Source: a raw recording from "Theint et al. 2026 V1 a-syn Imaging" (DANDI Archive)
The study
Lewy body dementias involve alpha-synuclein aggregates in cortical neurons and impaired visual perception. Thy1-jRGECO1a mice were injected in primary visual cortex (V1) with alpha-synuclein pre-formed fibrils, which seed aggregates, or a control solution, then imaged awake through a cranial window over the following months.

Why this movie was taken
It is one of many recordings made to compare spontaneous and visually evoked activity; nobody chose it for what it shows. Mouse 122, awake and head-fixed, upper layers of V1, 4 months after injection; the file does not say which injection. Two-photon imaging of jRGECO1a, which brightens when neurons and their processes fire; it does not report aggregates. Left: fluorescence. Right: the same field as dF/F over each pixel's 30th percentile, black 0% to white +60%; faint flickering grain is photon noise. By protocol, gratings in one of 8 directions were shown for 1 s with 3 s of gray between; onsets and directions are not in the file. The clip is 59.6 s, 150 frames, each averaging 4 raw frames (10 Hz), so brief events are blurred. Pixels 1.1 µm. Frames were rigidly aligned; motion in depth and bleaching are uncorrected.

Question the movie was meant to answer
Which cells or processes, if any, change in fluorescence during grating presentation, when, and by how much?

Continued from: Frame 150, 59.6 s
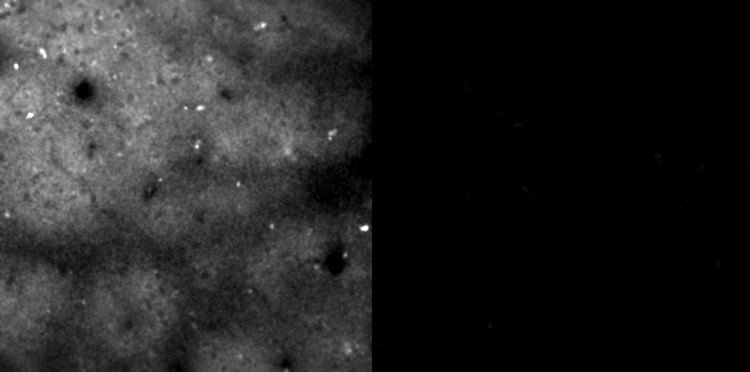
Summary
Excitatory neurons in upper V1 report spiking through calcium entry, which brightens jRGECO1a. Their interwoven axons and dendrites sum shared input as a neuropil signal, while single cells show their own bursts.

The neuropil repeatedly rose to 2-15% above baseline, often slowly, then fell, sometimes to 5-9% below it. The step into 3.6 s and every 4 s after it was downward in all 15 cycles, by 6.6 points on average within 0.4 s; it was weak near 39.6 and 55.6 s, and near 19.6 and 31.6 s the fall completed 0.4 s or more later. Averaged over the cycle, the signal climbs for about 3 s and then drops. Rises were less regular, and those at 0.8 and 24.0 s came early in the cycle.

Sparse soma-sized sources fired on separate schedules, reaching about 20-60%. These included the left-edge cell (1.2, 3.2, 46.4 s), the lower-right corner cell (24.0, 31.6, 46.4, 52.8, 55.6 s), a left-side cell (46.4-47.2 s), a low pair (25.6-30.4 s) and a lower-left neuron active for nearly 3 s from 40.8 s. Several fired while the neuropil was silent. The bright puncta did not dim at the falls and lateral shifts stayed within about a micrometre, so focus or laser changes do not explain the rhythm. Some movement probably accompanied the large events near 24, 31 and 46 s.

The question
The movie answers this partly. Activity changed, but without onsets none of it can be placed within a grating. The best candidate for a stimulus-linked change is the whole-field neuropil: up by several percent, then down on the 4 s cycle, as at 3.2-3.6, 15.2-15.6, 43.2-43.6, 47.2-47.6 and 51.2-51.6 s. Another gratings clip from this mouse and one from a second mouse also repeat every 4 s, a third mouse's gratings clip does so only weakly, and two black-screen clips, one from this mouse, do not. Elsewhere, neuropil responses to gratings are more reliable than those of neighbouring cells (PMC5519560). The fall could follow grating offset, or onset if gratings suppress ongoing activity; the slow climb and abrupt drop fit onset suppression somewhat better. Blood-vessel dilation also lowers apparent fluorescence during gratings (PMC12119086), but is probably too small and slow to explain drops of 5-13% in 0.4 s. Arousal locked to the cycle remains possible.

Individual cells changed by 20-60%, for example at 3.2, 22.4, 24.0, 29.2, 41.6, 46.4 and 57.6 s, but none was shown to follow the cycle reliably. One low, left-of-centre cell fired in five cycles (3.2, 19.2, 22.4, 51.2, 59.2 s), each time late in the rise, which is suggestive only. No direction tuning or effect of alpha-synuclein can be inferred.

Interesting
1. The falls keep time better than the rises. Ongoing activity, perhaps raised by arousal or anticipation, may be cut off by the stimulus. I am confident of the rhythm and fairly confident that it is stimulus-linked, but not of its cause. Align signals to logged onsets, vary the interval unpredictably, and record a calcium-independent fluorophore alongside locomotion and pupil size.

2. A lower-left site shows little distinct signal before 24 s, then recurs near 24, 26, 31, 38, 41-45 and 57-58 s, including during quiet neuropil. Its neighbours low in the field also become more active after the 24.0 s event. Those neurons may have entered a more excitable state, perhaps with arousal; the resting appearance of the tissue there changes little, so a shift in focus is less likely but not excluded. Confidence is low to moderate. Image a volume, with repeated sessions and direction-sorted trials.

3. Compact bright puncta persist throughout without calcium-like transients, dimming by several percent over the minute. They may be lysosomal indicator, known in these mouse lines (PMC6181368), or lipofuscin, and might mark cellular stress, but they say nothing about aggregates here. I am confident they persist, unsure what they are. Compare emission spectra and uninjected mice, then stain for LAMP1 and phosphorylated alpha-synuclein.

